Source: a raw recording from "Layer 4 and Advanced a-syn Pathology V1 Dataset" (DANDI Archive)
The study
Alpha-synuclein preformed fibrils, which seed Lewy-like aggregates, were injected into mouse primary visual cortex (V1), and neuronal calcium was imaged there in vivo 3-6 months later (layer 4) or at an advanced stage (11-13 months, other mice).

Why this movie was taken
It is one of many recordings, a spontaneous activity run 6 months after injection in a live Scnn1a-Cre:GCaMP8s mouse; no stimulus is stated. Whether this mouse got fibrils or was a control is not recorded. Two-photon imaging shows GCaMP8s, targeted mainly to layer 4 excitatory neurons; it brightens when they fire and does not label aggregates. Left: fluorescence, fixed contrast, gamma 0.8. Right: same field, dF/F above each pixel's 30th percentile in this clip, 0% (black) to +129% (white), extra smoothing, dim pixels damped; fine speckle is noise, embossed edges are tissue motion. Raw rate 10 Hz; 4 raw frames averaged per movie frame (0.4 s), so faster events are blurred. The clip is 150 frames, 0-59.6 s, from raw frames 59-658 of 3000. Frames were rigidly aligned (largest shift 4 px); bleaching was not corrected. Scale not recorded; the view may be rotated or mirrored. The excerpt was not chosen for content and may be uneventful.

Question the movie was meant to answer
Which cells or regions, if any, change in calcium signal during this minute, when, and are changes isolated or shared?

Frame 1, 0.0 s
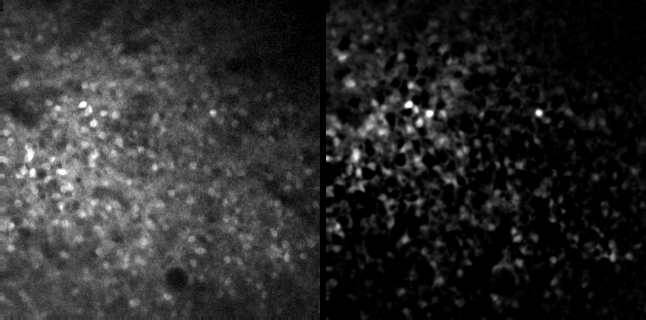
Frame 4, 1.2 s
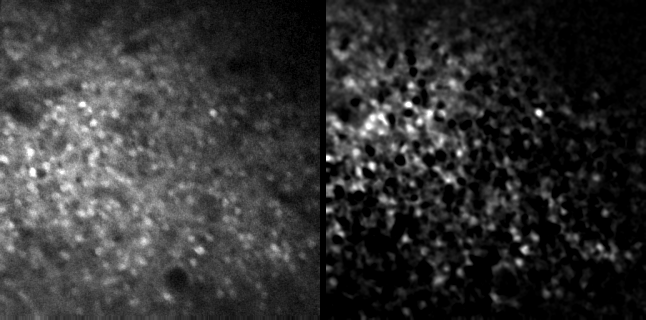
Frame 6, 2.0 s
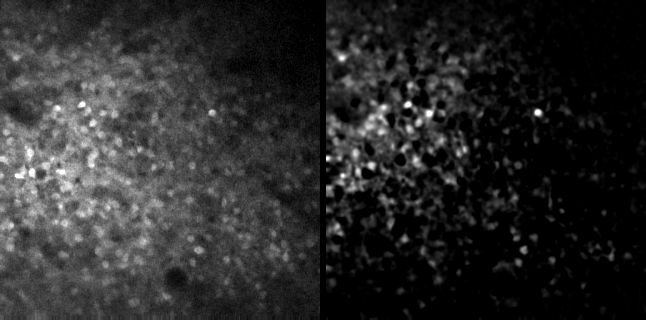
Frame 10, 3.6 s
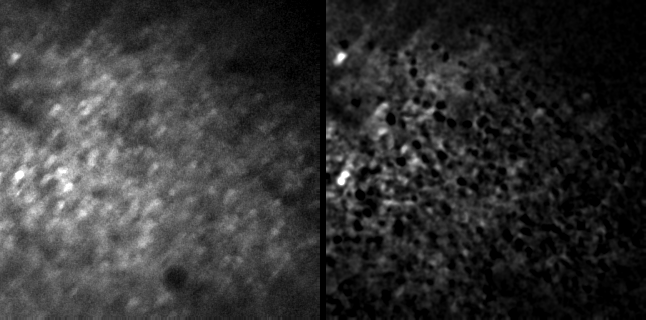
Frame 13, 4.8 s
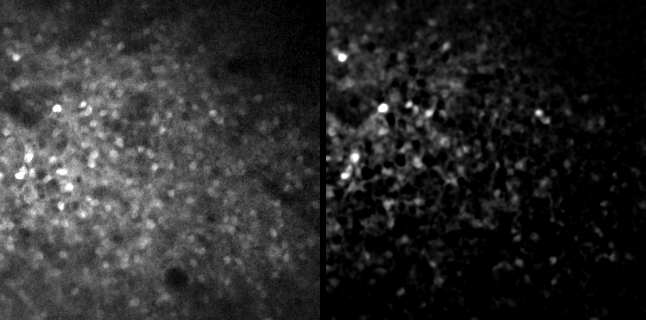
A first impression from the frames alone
Early dark cell-sized gaps sit where the neurons that dominate later appear. By eye across the close-ups, at least four sharp dark gaps of roughly 0-10 s coincide with somata seen later. These are the dense-part soma that fires at 50.8-52.4 s, the soma bright at 50.8-57.6 s, the soma that brightens at 48.0 s, and a small soma that stays raised from about 30 s to the end. The notes read the gaps as displaced tissue or as neurons that did not join in. The match gives them an identity: neurons below their own later baseline. Inference: they were mostly outside the focal plane early, so their slow appearance is refocusing and only bursts above the later baseline count as firing. The alternative, early silence followed by later activity in the same neurons, would be a real change of active set.

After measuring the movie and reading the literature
Early dark gaps reflect a moving focal plane
About a third of the dark spots at the start of this brain movie lie where neurons appear later, most likely because the microscope's focal plane slid through the tissue and the display makes a late-appearing cell look black beforehand, rather than because silent neurons switched on.

The question is whether early dark, cell-sized gaps are neurons that were silent and later fired, or neurons not yet in the focal plane. The direct test, a z-stack or second colour, does not exist here, so the answer is inferred from one clip.

The coincidence is real but partial. In the raised early region 28% of 180 dF/F gaps lie on a later soma (null 10.5%), while gaps do not favour early somata (8%). Three of the four named dense-side cells fit; the 50.8-52.4 s soma does not, because another cell lay beside or over it. Most gaps have no detected later soma. Nor are they raw holes: 2 of 230 raw early holes lie on later somata, fewer than chance. The display's baseline, each pixel's 30th percentile in this excerpt, makes any late-brightening cell black early. Processing therefore produces the gap appearance, and a longer excerpt would change it. Frame averaging and rigid alignment do not explain the raw exchange of structure: the same processing left 5 of 5 other movies stable.

That exchange is the main evidence. Of 297 early somata 121 vanish, and 125 of 301 later ones are new. Neuropil holes turn over too: 55% of late holes were present early, against 83-93% in five other movies. A simulated 40% swap of active somata in those movies keeps 77-87%, so exchanging active cells alone falls short, under one assumed brightness. The halves of the field change in lockstep, as do pixels away from somata, and an index from the opposite half predicts 92 of 114 new and, inversely, 83 of 107 lost somata. Sideways shifts do not rescue the match. About a quarter of the change follows a motion event at 3-4 s and over 90% is done by 30 s.

Some results do not fit simple drift: 22 of 114 new somata follow it weakly or not at all, and 26 have steps larger than their net change. Firing is therefore mixed in, as in (192,230), which rose at 45.2 s after the plane had settled. Matching to other sessions of this mouse failed.

I hold refocusing as the main cause at about 93%, for this clip only; direction, distance and cause are untested. The record mentions none of this. The nearest opened paper, PMC7318612, shows reciprocal brightening and dimming from z-motion in V1 boutons. Nothing biological remains as new. In practice, early-to-late comparisons of active cells in this clip are unsafe without depth correction.

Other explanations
(a) Real change of active set, as the main cause: about 4%. For: some new somata step rather than ramp (26 of 114), and (192,230) jumps at 45.2 s after the plane settled. Against: simulated swap does not reproduce the loss of holes; both field halves and pixels away from somata change in lockstep.
(b) dF/F display: certain as a contributor to the gaps. The 30th-percentile baseline turns any late-brightening pixel black early; raw holes do not sit on later somata (2 of 230). It cannot cause the raw turnover.
(c) Sideways shift or warping: about 2%.
(d) Bleaching or neuropil decline: dense area falls from about 270 to 225 units and raises the early surround, but does not exchange cell positions.
(e) Fibril pathology: untestable; injection status unknown and aggregates unlabelled.

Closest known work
Nearest: PMC7318612 (opened at passages). z-motion makes regions of interest change as they go in or out of focus; in V1 over 60 s one bouton dims while another at a different depth brightens. Same: reciprocal apparent signals in mouse V1. Different: boutons, locomotion-linked, reference volume available. It says somata change relatively little over a few micrometres, which counts against a very small shift here.
PMC5559509 (opened at passages): jumps and slow drift of single-neuron intensity from imaging-location shifts, which can be misread as activity. Different: auditory cortex, image motion corrected with a second fluorophore.
PMC8643497 (opened at passages): cortical calcium imaging in a fibril-seeded model; nothing on focal drift in the passages found.
Left as new: nothing biological, only that this clip is affected.

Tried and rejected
- Raw early holes as the later neurons: rejected, 2 of 230.
- Sideways realignment by blocks: no rescue.
- Aligning to other sessions of mouse 1085: correlation peaks suggested shared structure, but soma positions matched no better than null, even for kept cells. Not used. An independent anatomical check therefore failed to give support either way.
- Sliding baseline after 12 s: 8 of 289 late somata rose over 35%; one, (117,112) at 30.0 s, coincides with the plane jump. The test misses dim, slow or brief events and is not an activity rate.
- Gap matching alone as proof: partly circular, because the baseline comes from the same clip.
- Somata detected at both times are not drift-free: of 155, 61 follow the index and 33 follow it inversely.

